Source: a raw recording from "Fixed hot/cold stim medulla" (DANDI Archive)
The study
The authors image live larval zebrafish while the water flowing past them is warmed and cooled, and ask how neurons of the medulla represent hot and cold stimuli. Optical planes through the hindbrain were recorded one after another, each during its own run of the same temperature sequence of about 18 min.

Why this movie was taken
It is one plane (index 10) of many, from fish 92, 5 days post fertilisation, nac -/-; Elavl3-H2B:GCaMP6s; nobody chose it for what it shows, and it may be uneventful. The plane was aimed at the medulla; neighbouring regions may be included. The indicator sits in neuronal nuclei: each small spot is a nucleus, brighter when its neuron is active. One grey panel, 0.893 µm pixels, 0-1068 s in 171 frames, each a 6.3 s average, so faster changes are blurred. Temperature (°C, approximate): 24.5 at start; cooling to 18.5 at 28-78 s; stepwise warming to 32.9 by 219 s; near 32 to 309 s; cooling to 18 by 410 s; near 18 to 499 s; 24.5-25 at 538-624 s; near 32 at 655-745 s; cooling to 25 by 805 s and 18 by 922 s; from 971 s warming to 28 by 1008 s; 24.6 at 1050 s; 29 at the end. Smoothed; fixed contrast; no motion or bleaching correction; fine speckle is photon noise; focus may drift; orientation may be rotated or mirrored.

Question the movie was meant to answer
Does the fluorescence of nuclei in this plane change with water temperature, and if so where and when?

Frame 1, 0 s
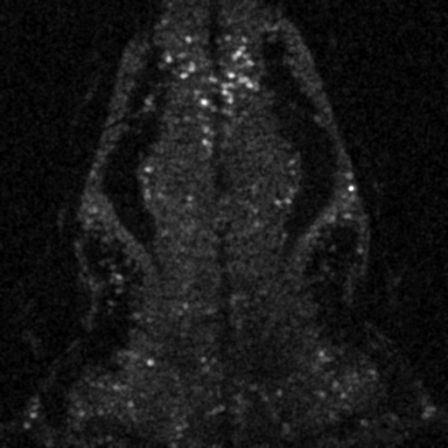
The system is the hindbrain of a 5-day zebrafish larva, cut optically so that both halves lie either side of a midline seam. In other work, thermosensory neurons of the trigeminal ganglia carry skin temperature into the hindbrain, where some neurons follow warming or cooling and others its rate, and reticulospinal and other premotor cells turn this into swimming and turning. Elavl3-H2B:GCaMP6s reports calcium in the neurons' nuclei, a slow proxy for spiking. The coming ramps ask which neurons follow heat, cold or change in either direction, and whether they repeat at the second cycle.

The fish is now at 24.5 °C, before any ramp, so this is its resting pattern. Most neurons in the central bulge are dim, while bright nuclei cluster on both sides of the midline toward the tapering end, probably the caudal medulla, though orientation is not certain. Smaller groups line both lateral edges of the bulge, and scattered nuclei are bright in the broad end. Dark spaces flank the bulge; bands carrying labelled neuronal nuclei enclose them, so they are more likely nucleus-poor neuropil than ear cavities. A few bright spots beyond the brain may be ganglion or skin cells. One frame cannot separate tonic firing from high indicator expression, or a response to scanning onset.

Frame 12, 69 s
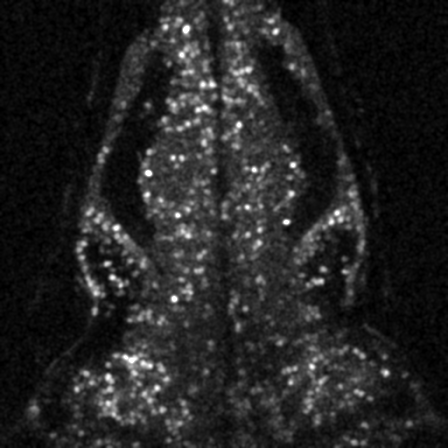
Cooling is accompanied by a recruitment of hindbrain neurons that starts locally and then becomes widespread. At 24.5 °C few neurons change; the slight shift in which nuclei are visible by 13 s may be focus settling. About 10 s into the ramp, nuclei in one lobe of the broad end brighten, then the opposite lobe joins, along with cells in and around the lateral pockets, which could be cranial ganglia. Between 57 and 69 s, as the water passes from about 21 to 19.6 °C, calcium rises much faster in many neurons: both lobes, the central bulge and the caudal-looking region, where active cells extend well beyond the resting clusters.

Early cells may carry cold or cooling-rate input. The late surge perhaps adds premotor and arousal activity, such as a swim bout, since nuclear GCaMP lags and sums spikes. Even the dim tissue between bright cells of the bulge gains about half its signal, so out-of-focus or weakly active neurons contribute, or cold acts on many cells directly. The dark spaces stay dark and the same nuclei brighten in place while the brain slides only 2-3 µm, so focus is unlikely to explain it all. One ramp cannot separate cold level from cooling rate.

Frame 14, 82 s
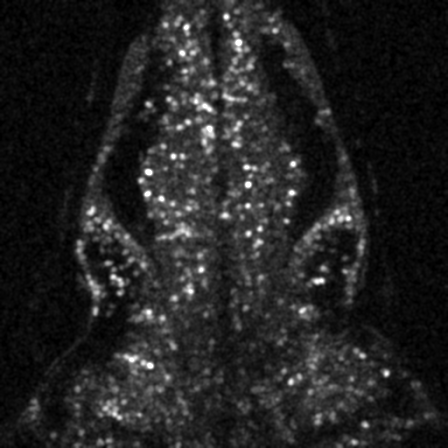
The broad cold-phase activity peaks at 75 s and starts to contract as cooling stops near 78 s. At 75 s neurons in the caudal-looking region, the bulge and the lateral pockets are brighter than at 69 s. By 82 s the two broad-end lobes have lost nearly half or more of their added calcium signal, one lobe keeping mainly an oblique row of bright cells, and the pockets dim too, while the bulge gives up less.

The fading nuclei stay recognisable: the oblique row, the pocket cells and the bulge pairs hold their arrangement from 75 to 82 s about as well as from 69 to 75 s. Most of the loss is therefore probably falling calcium. Neurons driven by cooling rate would fall off like this, but the water has also rewarmed to about 19.4 °C, close to its value at 69 s, and the pockets and bulge have returned to about their 69 s signal. Cells reporting cold level would do the same. Nuclei along the bulge's edges stay bright throughout, so they do not track this transition.

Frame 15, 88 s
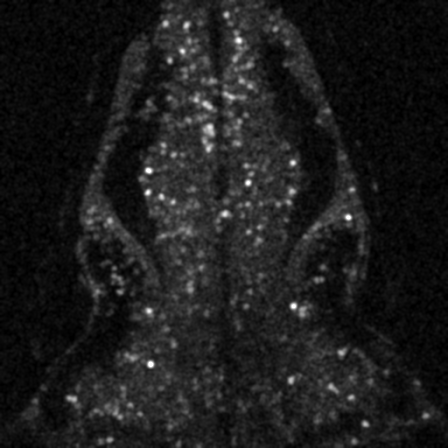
Cold-phase activity is now collapsing across much of the plane as the water warms from 18.5 to about 21 °C. Neurons in the lateral pockets, the central bulge and the broad-end lobes lose nuclear calcium signal together, and most of the caudal-looking cells dim more modestly. Many bulge and pocket nuclei can still be recognised in place, so falling calcium probably accounts for most of their loss. The lobes change their pattern of nuclei more than at the previous step, and the pocket walls fade too, so some depth change is likely there.

The water is now as cold as it was at 57 s on the way down. The bulge is still at least as bright as it was then, which fits a report of cold level with a slow indicator. Pocket and lobe cells have fallen below their 57 s signal, as expected if cooling itself, or an adapting cold input, adds to their drive. Decay after a swim or arousal burst would look similar.

A minority does not follow. Nuclei on the bulge edges stay bright, one cell of the oblique row persists while its neighbours fade, and a cell just beyond one pocket brightens, roughly mirroring a bright cell opposite. These could be early warming-responsive neurons, but later warming steps must confirm that.

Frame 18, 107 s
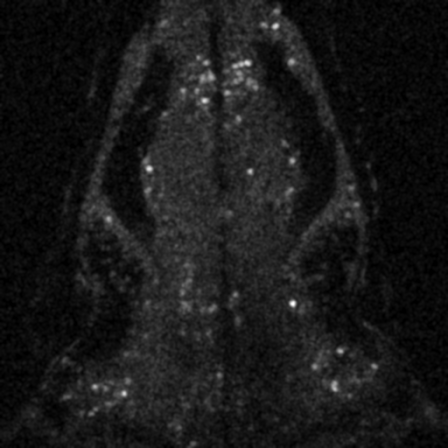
The hindbrain is losing the rest of its cold-phase activity as rewarming proceeds, and what remains resembles the sparse pattern described at rest. Neurons across the central bulge fade stepwise from 88 to 101 s and are nearly silent by 107 s, apart from one persistent nucleus and those along the edges. The gradual decline suits nuclear calcium clearing after drive from cooling has stopped. In the caudal-looking region, the outlying cells go dark while a compact group on each side of the midline stays or becomes bright.

Some depth change remains likely: the broad-end lobes now show different nuclei, one lobe with a loose ring, and the pocket contents and contours have altered. Thermal focus drift could therefore mimic both the cold recruitment and its reversal. Candidate warming cells include the newly visible medial row between the pockets and a few near the tapering end's outer edge. The cell beyond one pocket stays bright, but its supposed partner is gone by 101 s, so the earlier suggestion of a warming-responsive pair no longer holds.

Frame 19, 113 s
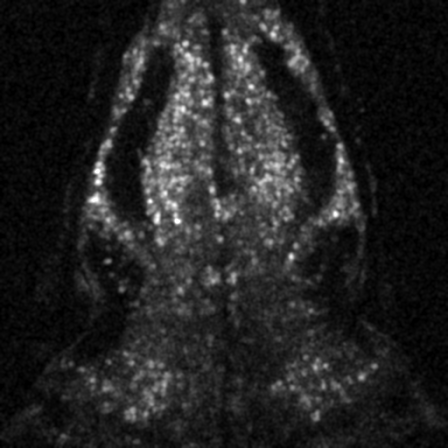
Neurons throughout the medulla become active almost together at 113 s, just after rewarming has ended and with the water almost steady near 24.5 °C. Within one 6 s average, the nearly silent bulge fills with calcium-bright nuclei on both sides, as do the caudal-looking region and the thin bands beyond the dark spaces. Neurons between the pockets change less, and a patch in the bulge stays dim, so recruitment is broad but not uniform.

Such abrupt bilateral onset suits a brain-state or motor event, perhaps an arousal burst or struggle, better than graded tracking of temperature. The cells involved are not simply those of the cold surge: the bulge and outer bands gain most here, whereas the pockets and lobes, which led in the cold, gain little.

The outlines of the bulge, bands and midline hold, so most of this is probably activity. The lobes show new nuclei, the ring is lost and the persistent cell beyond one pocket fades, so a small depth shift may contribute there.

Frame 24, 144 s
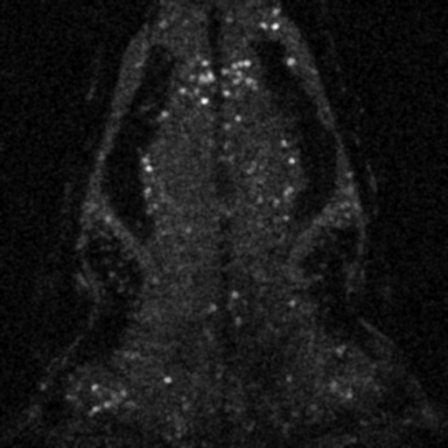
The medulla-wide burst ends almost as abruptly as it began: most of the calcium signal is lost within one 6 s average, and the residual grain in the bulge fades by about 132 s. The water meanwhile drifts down slightly to 23.5 °C by 137 s and then begins to warm, reaching about 25 °C at 144 s, so the burst neither needs nor follows a temperature ramp. A brief synchronous discharge, perhaps tied to a struggle or arousal, followed by nuclear calcium clearance fits best. The outlines hold through onset and loss, which leaves only a small part for depth shift.

The burst uncovers a stable minority. Paired groups beside the midline toward the tapering end and cells along the bulge edges stay bright to 138 s, then the medial cells dim by about a fifth as warming starts. Because similar groups were bright at rest, tonic firing or high expression is likelier than warming drive. A small group in one half of the bulge has largely faded by 144 s. Cells on one outer edge near the taper persist and remain warming candidates. Nuclei in the broad-end lobes and pockets keep changing, so focus there remains uncertain.

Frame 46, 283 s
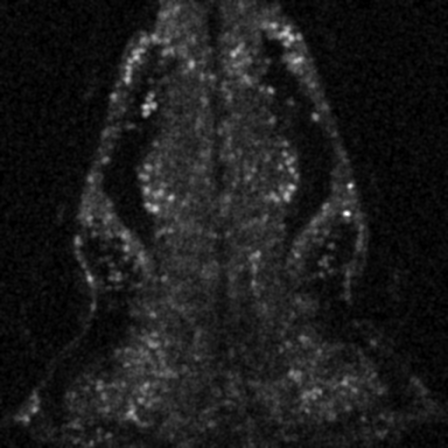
Heat now engages a distinct, sustained hindbrain population. After a first warming step to 30 °C at 164 s, the water cools back to about 28 °C by 193 s, and through 170-188 s the medulla stays mostly quiet, apart from a passing group between the pockets. Warming resumes, and by 214 s, near 32 °C, neurons along both bulge edges, behind the bulge and in the lobes are active. By 239 s much of the bulge and the tissue behind it has dimmed again, but clusters on both bulge edges persist to 283 s, joined by rows in both outer bands near the taper and a compact group beside one dark space.

Cells that hold their calcium on a steady 32 °C plateau probably follow heat level rather than warming rate. The two bulge edges also rise and fall together, with shared peaks at 251, 270 and 283 s while temperature barely changes. Much of the bulge and lobes takes part in the strongest pulse, so swim bouts or arousal may ride on the heat signal. The bulge-edge cells are therefore not simply constant, as I suggested earlier.

The medial groups near the taper fade through 144-170 s and stay dim at 195-201 s, when the outlines briefly return toward their resting shape, so heat may suppress them. Contours shift strongly at 214-226 s. By 245-251 s they are again closer to rest while the bulge edges are bright, so depth alone does not create the heat pattern.

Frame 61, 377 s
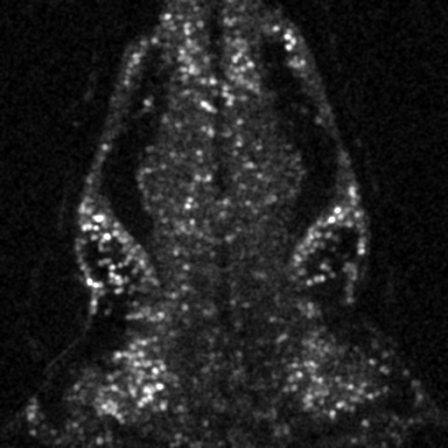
Cooling shuts down one hindbrain population and, after a delay, recruits another. The bulge-edge neurons hold their calcium to 314 s, fade by 327 s and are nearly silent by 346 s, at roughly 27 °C, as expected of heat-driven cells. The outer-band rows do not fit that class as I suggested: they stay bright or strengthen to 346 s and weaken mainly on one side by 377 s.

Some medial neurons near the taper and in the lobes brighten by 327-346 s. Both groups then expand, and the pockets and their walls join strongly between 364 and 377 s, at about 24 to 22.5 °C. Cooling at a similar rate began at 309 s, so rate alone is not enough; these cells may also need temperature to fall below a threshold.

At 364 s the whole bulge and a midline cluster between the pockets light up, then largely fade by 377 s while the pockets strengthen. This probably separates another brief arousal or motor event from sustained cold drive. The recurrence favours thermal responses, though temperature-linked focus drift would also repeat.

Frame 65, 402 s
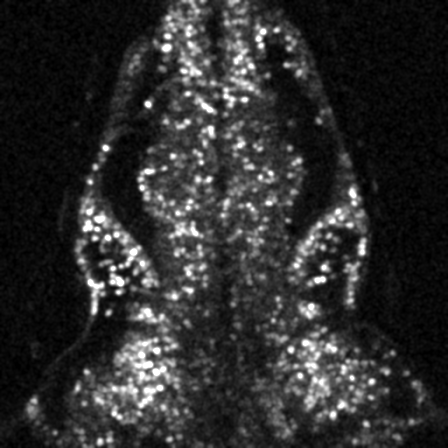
Deepening cold recruits hindbrain neurons step by step, unlike the abrupt burst at 364 s. As the water falls from about 22.5 to 19 °C, calcium rises over successive averages in the lobes, the caudal-looking medulla and then the bulge, fastest after 390 s. Cooling speed is roughly constant, so growing recruitment suggests dependence on how cold it is, although slow nuclear calcium could also accumulate from steady drive. In larvae cooled to 11 °C, hindbrain neurons show a broad calcium surge that may be physiological rather than sensory [PMC8996001], so part of the spread could be a direct effect of cold on the cells.

Many pocket, lobe and bulge nuclei brighten in place, supporting real activity. The midline tissue between the lobes stays dim and the outer bands near the taper fade on both sides, so a uniform thermal effect on GCaMP is unlikely. However, a newly visible curved profile beside the bulge and a rearranged band opposite indicate some depth shift. A column between the pockets responds more strongly on one side, perhaps because the plane is tilted.

Bulge-edge nuclei are active again, so I should not have treated that edge as purely heat-driven: it may mix heat and cold cells or contain cells responding to both extremes.

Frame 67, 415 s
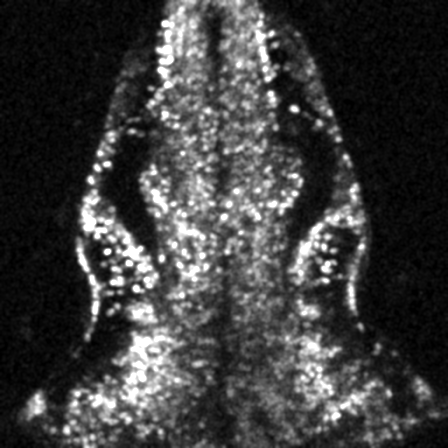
The cold-driven rise reaches its peak just as cooling ends near 18 °C, and the fish has moved, bringing a different level of hindbrain into the plane. At 408 s, cells recognisable from 402 s, such as the elongated one beside the midline, persist under a new haze, as if one average blended two positions, while the bulge, lobes and pockets have all brightened further. By 415 s many of those landmarks are gone. The bulge margin is reshaped, densely packed bright nuclei fill the medulla, and rows of bright neurons line both edges of the tapering region.

Displacement does not account for the brightness. A very similar level lay in the plane at 220-226 s, when the water was near 33 °C. The bulge and the edge rows were then three to four times dimmer than now. The extra signal is therefore mostly calcium, added by deep cold and perhaps by the struggle that displaced the brain. Because the edge rows were dim in heat, they may be cold-responsive, although they were not seen at this depth before the surge. Pockets and lobes remain bright, which fits continuing cold drive, but their cells have also been rearranged.

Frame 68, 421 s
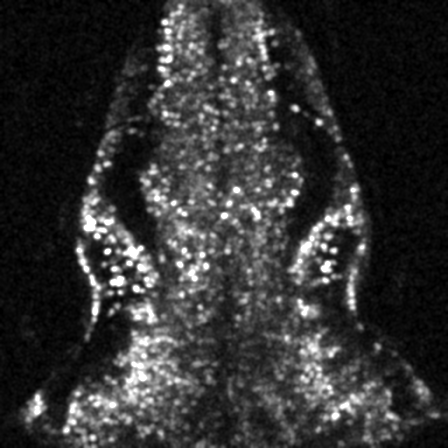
Calcium now falls across much of the medulla while the water stays near 18 °C, so this widespread activity does not simply follow cold level. The pocket cells, the bulge margin and two cells beyond one dark space keep their positions, unlike at the previous step, so much of the loss is probably real. The densely packed bright nuclei of the bulge and tapering region lose about a third of their signal, leaving scattered bright nuclei, and the edge rows weaken, more on one side. Decay after a struggle or arousal burst would fit, as would loss of drive from cooling itself.

Neurons in the pockets hold their signal better and the lobes dim only modestly, which suits sustained cold drive or slower calcium clearance. Some discrete nuclei near the midline toward the taper look newly distinct, so slight settling in depth may continue. This decline in a largely stable plane supports reading the filling at 415 s as mainly activity.

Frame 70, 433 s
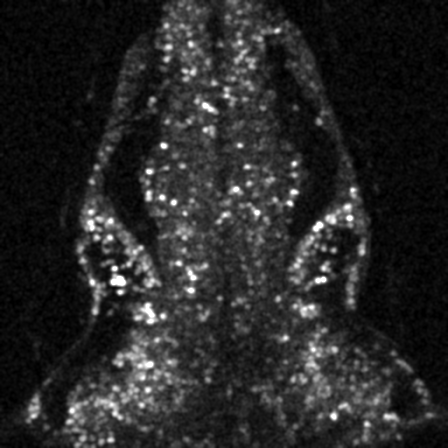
Neurons across the plane keep losing calcium while the water stays near 18 °C, and the decline now reaches the pockets. To 427 s, the medulla, lobes and pocket walls dim with most cells still in place, as expected of nuclear calcium clearing after cooling drive or a struggle ends. The pockets therefore do not show the sustained cold drive I suggested at 421 s; slow clearance or adaptation fits better, although a bright pair in one pocket persists.

By 433 s some loss probably comes from depth. The edge rows near the taper break up, several pocket nuclei are replaced, and the elongated cell beside the midline, a landmark at 402 s, is clear again. The brain may be relaxing back after its displacement, so newly distinct medial nuclei near the taper need not be newly active. Bulge-edge nuclei on both sides remain bright through the general decline, making them better candidates for sustained cold or tonic activity, but expression level could also explain them.

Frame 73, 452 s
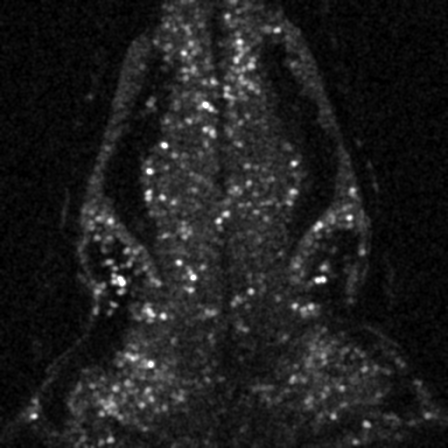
Cold-phase activity keeps waning although the water stays near 18 °C, so most of these neurons do not simply report how cold it is. Neurons in both lobes, the pocket walls and the central bulge lose calcium gradually through 440 and 446 s, many while holding their positions. The decline since 415 s now spans more than 30 s, longer than clearance of one nuclear calcium burst would probably take. My clearance reading at 433 s is therefore incomplete: input that adapts after cooling ends fits better.

A sparse set persists: a cluster in one pocket, a pair in the other, the elongated medial cell and several bulge-edge nuclei, though others along that edge weaken. These could carry sustained cold drive, fire tonically or express more indicator.

Slow depth drift still contributes. A curved profile in one lobe sharpens at 440 s and then goes, and cells emerge below one pocket and beside the midline as neighbours fade, so these are not secure new responses.

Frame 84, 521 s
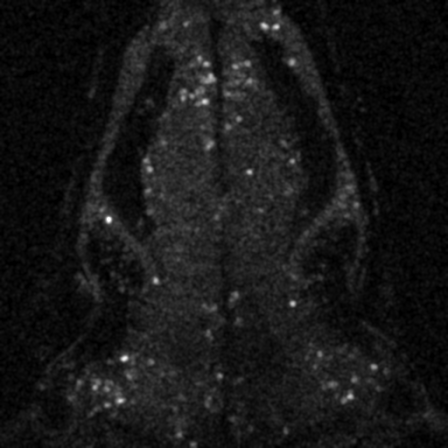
Rewarming switches off a population of hindbrain neurons that had stayed active through the cold plateau. Up to 496 s, near 18 °C, pocket cells weaken only slowly, the oblique row in one lobe holds or gains calcium, and the caudal-looking medulla stays busy. Once warming begins at about 499 s, all three dim by 509 s. By 521 s, probably near 22 °C, the pockets are almost silent, the row is reduced mainly to one cell, and the medulla has shrunk toward its resting paired medial groups.

This loss repeats the first rewarming and suits sustained, partly adapting cold drive, so I dismissed that too readily for the pockets at 433 s. Warming could also actively inhibit these cells.

Nuclei at one pocket's apex and inner wall stay put and bright while their neighbours fade, which argues against wholesale focus loss to 509 s. By 521 s altered lobe nuclei and contours suggest some depth shift has joined in.

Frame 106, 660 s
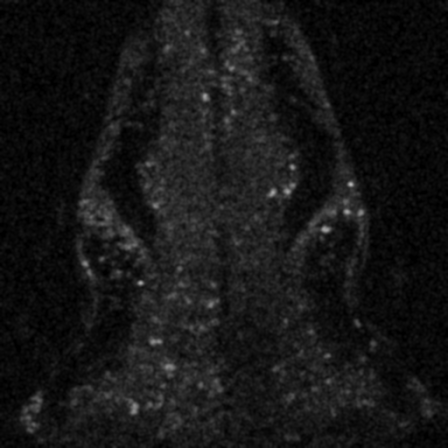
At a steady 25 °C the hindbrain returns to its resting pattern. The paired medial groups toward the taper brighten by 547 s and keep the same cells to 616 s, while remaining lobe activity from the cold fades by 565 s. In this stable plane, a compact group in one half of the bulge is active at 565 s, silent by 584-591 s and active again at 609-616 s, while its mirror site stays flat. Temperature cannot explain that; spontaneous firing or one-sided motor activity could.

As warming starts, the medulla fires a brief bilateral burst. Cells in both halves of the bulge begin to brighten at 622 s, and at 628 s the bulge, its edges and both outer bands are bright together; by 635 s nearly all of this is gone. Resting medial nuclei, edge cells and outlines hold through it, so it is neural rather than a depth shift. Its layout repeats that at 113 and 364 s, which favours a stereotyped arousal or motor event.

Many medial cells dim by 635-641 s while the outlines and a bright pair near the taper hold, which supports heat suppression, although some dimming began before warming. A one-sided column between the pockets, already active at 25 °C, strengthens. By 660 s, near 32 °C, the midline, outer bands and lobes have changed shape, so the near-complete medial loss is probably partly depth shift. A bulge-edge cluster is bright, mainly on one side.

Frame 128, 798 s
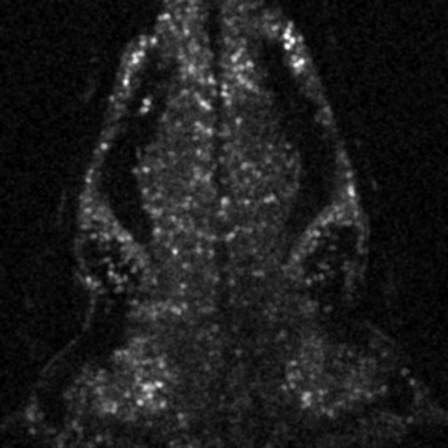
Heat-driven neurons on both bulge edges hand over to a medial population as the water cools. At about 32 °C, edge cells are active on both sides by 685 s, dim at 704 s and strengthen again by 729 s, when a curved profile and altered margins indicate a depth shift. From 754 to 798 s, as water cools toward 25.5 °C, most of them fade. The paired cells in one dark space, the elongated medial cell and the outer-band clusters stay in place, so this is probably a real fall in calcium. My 660 s note undervalued this repeat, which proves bilateral.

Medial neurons near the taper are active by 754 s, then bulge and lobe cells join progressively. This activity exceeds the rest described at steady 25 °C, favouring cooling direction or rebound from heat over absolute temperature. Some taper cells were bright at 685 s, so simple heat suppression is doubtful. The outer bands stay bright through cooling, so they do not track heat alone.

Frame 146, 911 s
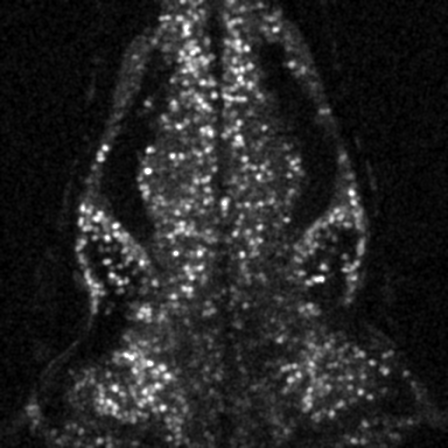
Hindbrain neurons first fall quiet after heat, then are recruited by deep cold, slowly and then in a surge. Between 798 and 854 s, neurons in the outer bands, bulge and lobes lose calcium, leaving mainly the paired medial groups near the taper. From 854 to 892 s those groups keep largely the same cells, while bulge-edge nuclei on both sides, lobe cells and pocket cells brighten gradually. By 911 s, at about 19.6 °C, the medulla, pockets and lobes are broadly active.

This is the third cooling to end in a similar late surge. The water cooled just as fast from 31.6 to 25.4 °C at 745-805 s, about 0.1 °C per second, without one. A cold threshold, near 21-22 °C, therefore explains the surge better than cooling rate, perhaps with arousal or a direct effect of cold on the cells added. Transverse medial rows and bulge-edge cells brighten in place, while the outer bands near the taper stay mostly dim, arguing against a uniform thermal effect. A cell in one dark space reappears, so depth shift still contributes.

The fading before 854 s, while the water drifts only from 26 to 24.4 °C, makes post-heat rebound likelier than the simple cooling-direction response I allowed at 798 s. The outer bands now fall silent too, so they follow heat and its immediate aftermath.

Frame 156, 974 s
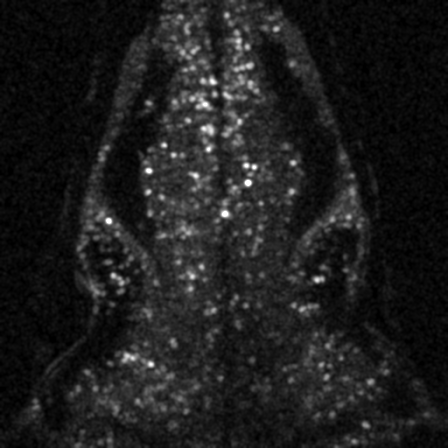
The cold-driven population peaks as cooling ends near 18 °C, then adapts while the water stays cold. Neurons in the lobes, pockets, bulge and medulla strengthen to 924-930 s. By 942 s altered contours and blurred nuclei point to a depth shift or movement, so the first drop is ambiguous. From 955 to 974 s the outlines largely settle, and lobe, pocket-wall and bulge nuclei fade in place, which probably reflects falling calcium.

Most of this loss precedes rewarming at 971 s, and it repeats the decline on the second cold plateau. Input tied to cooling, or an adapting response to cold, fits better than a steady report of cold level, though arousal could decay alike. My 521 s note therefore probably credited rewarming with too much of the pockets' silencing.

Part of one lobe's oblique row, a pair in one pocket and the medial groups near the taper persist, as after the second cooling. A nucleus at the midline and a few bulge cells stand out from 942 s on, but the shift means their onset is not a secure response.

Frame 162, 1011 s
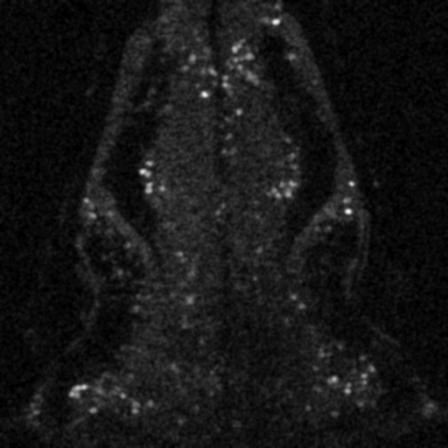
Rewarming switches off the remaining cold-phase activity, a brief medulla-wide burst follows, and a bilateral heat-type population then takes over. From 974 to 986 s, pocket, lobe, bulge and medullary neurons dim rapidly while many landmarks hold, so calcium is probably falling, and faster than on the preceding plateau.

By 993 s the midline and lobes look different, and at 999 s, near 25 °C, the bulge, outer bands and lobes brighten throughout while the pockets respond little. The smeared nuclei show that the fish moved during this average. The spatial layout of the burst closely repeats that at 113 and 628 s, so a stereotyped motor or arousal discharge, perhaps a struggle, fits better than another depth coming into view. Almost all of it is gone by 1005 s, as quickly as at 628 s, when the plane was still; nuclear calcium can evidently fall that fast here.

Clusters on both bulge edges then stand out and persist to 1011 s, near 28 °C. This further appearance with warming strengthens their heat assignment and suggests they respond below 32 °C or to warming rate, although the burst and movement hide their exact onset. Several cold-phase edge nuclei had faded first, supporting a mixed edge. Sparse medial activity near the taper survives.

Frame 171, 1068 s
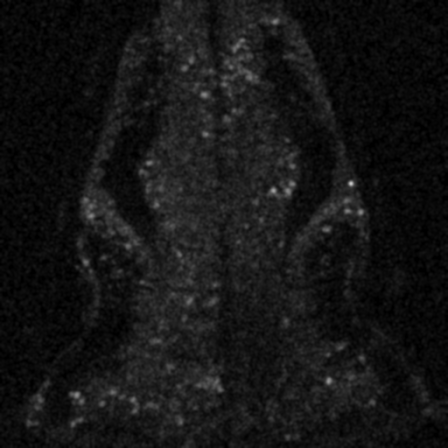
A mild temperature reversal makes two hindbrain populations trade places. As the water cools from 28 to about 24.6 °C, the bulge-edge neurons weaken, most clearly on one side by 1043 s. Meanwhile the paired medial groups near the taper brighten, as do a one-sided column between the pockets and some pocket-wall cells. When warming resumes, the medial groups dim by about a quarter between 1049 and 1062 s while keeping their positions, which makes the heat suppression I doubted at 798 s more plausible.

At 1068 s, near 29 °C, part of one bulge-edge cluster brightens again, but the opposite edge does not, and the contours change in the same average. This last return is therefore only weak support for the heat assignment.

The column peaks at 1043-1049 s and fades by 1055 s. It also strengthened during earlier warming, so it is not simply a cooling detector. Lobe rows disappear by 1030 s and partly reappear by 1068 s amid altered contours, so temperature-linked depth drift probably shapes that region and may contribute elsewhere.

